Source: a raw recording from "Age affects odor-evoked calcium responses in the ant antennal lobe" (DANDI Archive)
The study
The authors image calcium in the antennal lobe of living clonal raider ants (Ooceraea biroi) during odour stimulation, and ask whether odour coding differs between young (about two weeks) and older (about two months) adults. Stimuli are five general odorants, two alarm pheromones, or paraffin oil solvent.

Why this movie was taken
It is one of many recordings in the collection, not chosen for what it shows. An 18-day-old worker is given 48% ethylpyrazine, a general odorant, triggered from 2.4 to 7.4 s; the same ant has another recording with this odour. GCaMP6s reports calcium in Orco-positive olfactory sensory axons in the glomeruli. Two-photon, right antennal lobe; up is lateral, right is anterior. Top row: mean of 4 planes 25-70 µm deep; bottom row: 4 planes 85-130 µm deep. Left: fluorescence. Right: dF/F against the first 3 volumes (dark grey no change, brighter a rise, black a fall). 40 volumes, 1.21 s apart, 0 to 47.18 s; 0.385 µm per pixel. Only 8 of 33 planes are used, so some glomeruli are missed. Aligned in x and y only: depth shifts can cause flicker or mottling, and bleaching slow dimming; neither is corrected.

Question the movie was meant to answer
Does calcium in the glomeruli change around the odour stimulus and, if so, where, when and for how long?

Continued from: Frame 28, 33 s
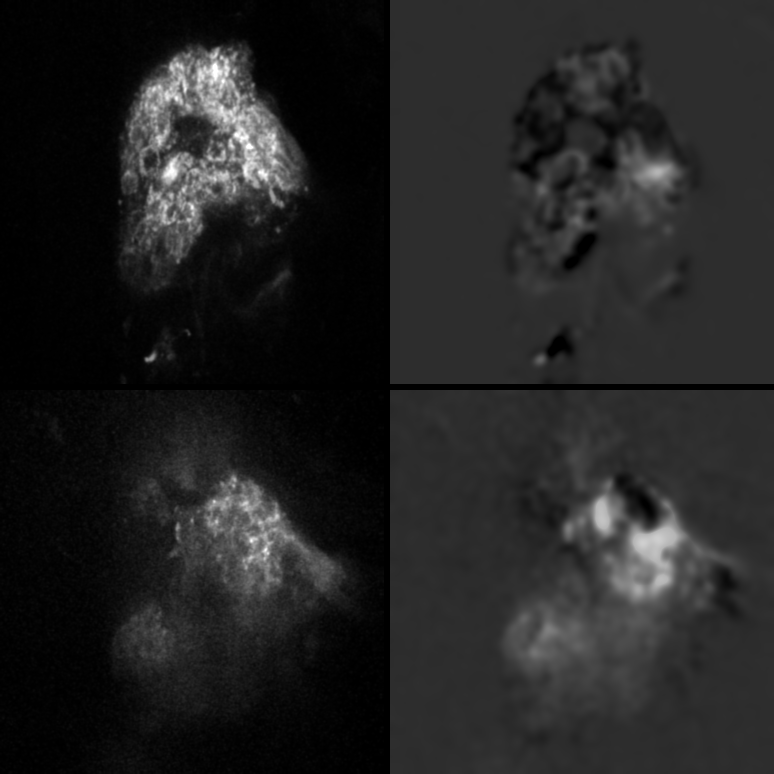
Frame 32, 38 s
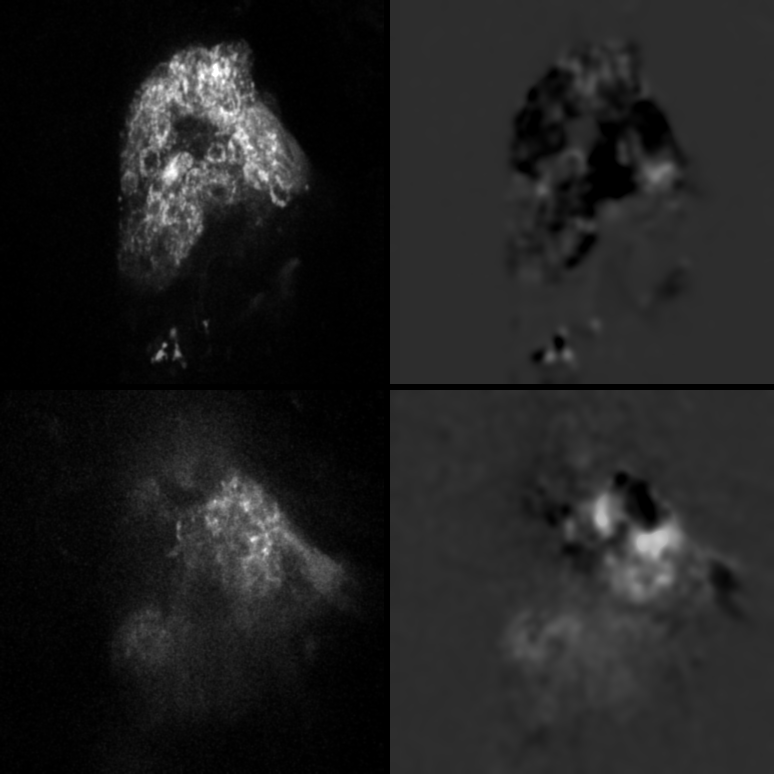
The ethylpyrazine response is fading slowly, but terminals just inside the tract still hold about twice their resting signal some 30 s after the trigger ended. At 34 s GCaMP6s rebounds across the main deep group and the medial-posterior cluster as the tract's anterior end rises above baseline, so the 33 s drop was mostly positional. The deep sites then dim stepwise through 38 s as the tract falls again, so movement shares in this decline too.

The tract is similarly low at 33, 36 and 38 s, and at each of these the deep sites are weaker than before. The loss is smallest in the lateral peak, larger in the medial part of the main group, and largest in the medial-posterior cluster, which has only a little of its rise left. Receptor classes may differ in how long their neurons keep firing or in how fast their terminals clear calcium. The exact size of the step to 38 s is less trustworthy, because superficial terminals along the medial border drop sharply and rings reappear around the unlabelled gap.

The superficial spot dims at 38 s but stays above baseline. The anterior-lateral glomeruli and, above them, superficial anterior terminals keep losing signal, which bleaching, slow drift or a real fall in calcium could cause.

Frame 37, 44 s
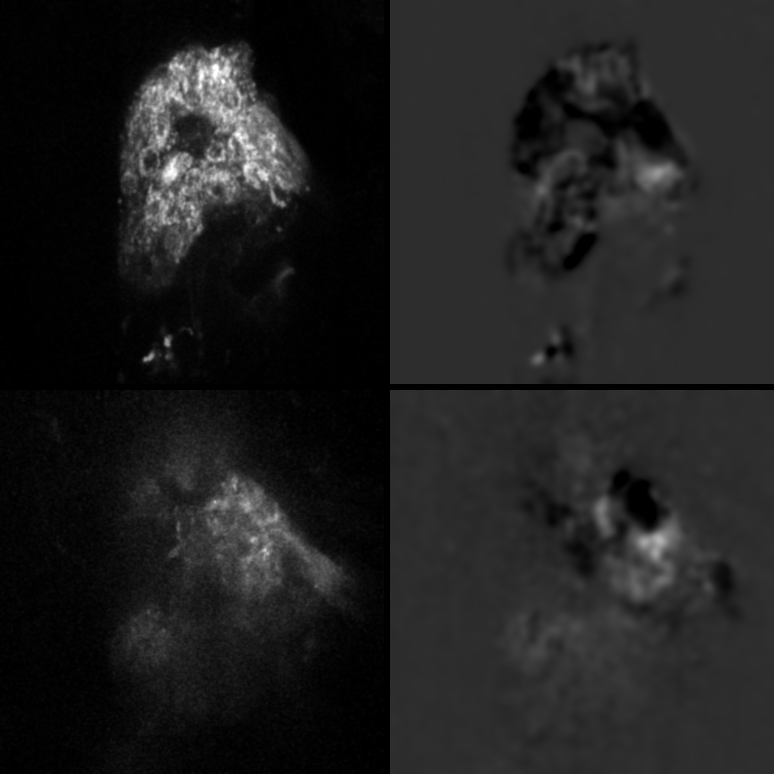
The ethylpyrazine response is fading slowly, but some deep terminals still hold raised calcium about 36 s after the trigger ended. At 39-40 s GCaMP6s rebounds in the medial peak of the main deep group and in the medial-posterior cluster as the anterior tract rises above baseline, so part of their 38 s loss was positional. The lateral peak just inside the tract does not rebound; it holds near twice its resting signal through 40 s. All of these sites are weaker or no stronger by 41-42 s, and they drop at 44 s as the tract's end falls below baseline again.

The tract is equally low at 38 and 44 s, and between them the rise roughly halves in the lateral peak, the medial peak and the medial-posterior cluster, and nearly does so in the posterior-lateral patch. Falling sensory-neuron firing and gradual calcium clearance would fit. The match is imperfect, because the superficial medial-border loss seen at 38 s has partly recovered, so depth still differs. Bleaching adds little over this span, since the superficial lobe as a whole does not dim.

The superficial spot over the main group persists through both swings. The anterior-lateral glomeruli fall further below baseline, so they and the responding sites now differ most clearly.

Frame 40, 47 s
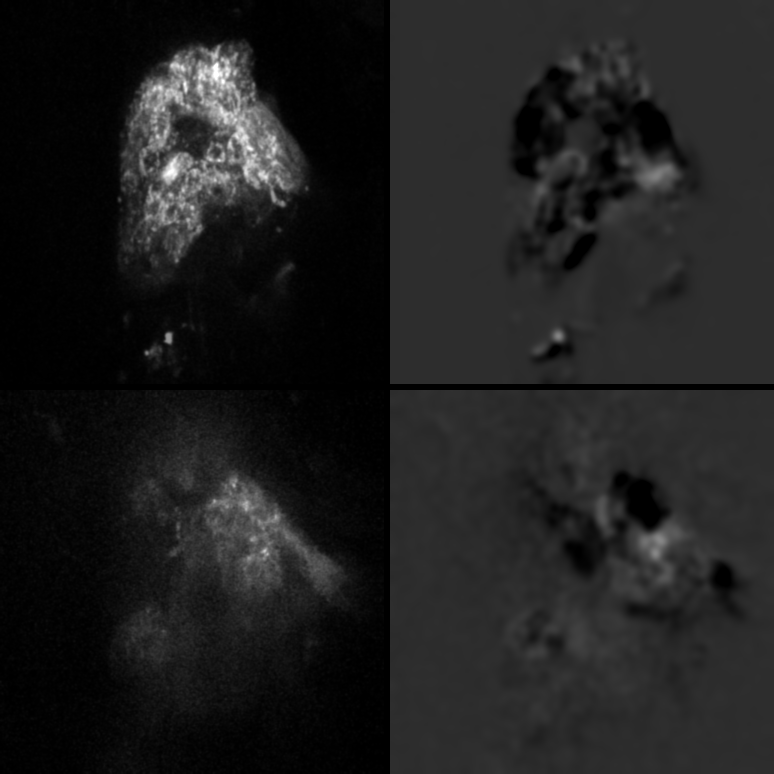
Terminals just inside the tract still hold raised GCaMP6s signal about 40 s after the trigger ended, though the ethylpyrazine response has mostly faded. At 45-46 s the lateral peak holds and the more medial peak and medial-posterior cluster recover only slightly, as the tract returns to around baseline. At 47 s these sites drop together as the tract's end falls well below baseline, so tissue movement again explains most of the fast change.

The best comparison is with the very first volume, before odour, when the tract was almost as low. Against that volume the lateral peak is still about 55% brighter, the medial peak about a third and the posterior-lateral patch about a quarter, while the medial-posterior cluster is back near its resting level. Calcium therefore seems to have cleared almost fully in the cluster but not yet just inside the tract. The superficial spot above also remains about 30% above baseline.

The low anterior-lateral glomeruli have become a separate change: near baseline during the plateau, they have lost more than a third of their signal by now. That loss has built up gradually and follows the tract's swings only weakly, so it is not the fast movement. Slow displacement, bleaching or reduced calcium in those terminals remain possible.

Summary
Olfactory sensory axons end in antennal lobe glomeruli. When odour drives spikes, calcium enters their terminals and GCaMP6s brightens. In most insects each glomerulus serves one receptor class, so the pattern of active glomeruli carries odour identity.

Before odour (0-1 s), the tissue was already moving in depth. From about 5-6 s, GCaMP6s rose in a deep glomerulus inside the anterior tract and in a superficial spot above it, then by 7-8 s in medial neighbours, a posterior-lateral patch and a medial-posterior cluster. The deep sites reached their highest level at 11-16 s, about two to four times rest, and held it to about 21 s apart from a 12 s dip, long after the 7.4 s trigger end. From 22 s they dipped and rebounded with the tract as the tissue shifted, and faded steadily underneath, to about half by 30-35 s. At 47 s the cluster was back near rest, while the sites inside the tract and the superficial spot were still raised.

Movement shapes the volume-to-volume steps, but the plateau and fade are mainly signal in the terminals: the deep rises far exceed pre-odour swings, and the fade appears at every active site when volumes with a similar tract are compared.

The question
Largely answered. Calcium rises after odour, from about 5-6 s, in deep glomeruli inside the anterior tract, a posterior-lateral patch and a medial-posterior cluster, and in one superficial anterior-medial spot. It is raised for at least 35-40 s in the longest-lasting sites. The number of glomeruli is uncertain, because neighbours merge and planes are missed.

Other recordings support odour as the cause. The same superficial anterior-medial spot rises, and stays raised, in this ant's repeat and in two other ants given ethylpyrazine. In a solvent recording, from an older ant, the corresponding edge stays flat and the deep lobe shows only mottling. The deep response is less repeatable: strong and prolonged in one other ant, weaker in this ant's repeat and almost absent in a third ant. Depth of the sampled planes could cause part of that difference.

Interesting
1. The response starts about 2.5-3.5 s after the trigger and long outlasts it. In this same ant isopropanol also begins near 5 s, but its deep response is largely gone by about 30 s. Slow GCaMP6s or general slow calcium clearance therefore explains the length poorly; lingering ethylpyrazine or receptors that keep responding to it is likelier. In flies, most glomeruli return to baseline within a 20 s recording of a 10 s odour, though prolonged responses are common (PMC5960692). Confident that it outlasts the pulse, unsure why. Measuring odour at the antenna and recording sensillum spikes would separate these.

2. The superficial spot keeps its rise while terminals along the border beside it swing by up to 40% with movement. It is probably a glomerulus, or the top of a deeper one, that responds reliably to ethylpyrazine. In this ant isopropanol raises the same area only briefly. Fairly confident that it responds; identity unknown. The missing planes between the two rows would show whether it joins the deep glomerulus below.

3. Deep anterior-lateral glomeruli and posterior and anterior superficial terminals fall slowly below baseline from about 22 s, while a bright superficial glomerulus and the lateral terminals do not. Uniform bleaching does not fit that patchiness. Slow displacement is possible; presynaptic inhibition of sensory terminals through GABA receptors, known in flies (PMC4994068), is a guess. Solvent trials in the same ant with depth correction, then GABA-receptor blockers, could distinguish them.

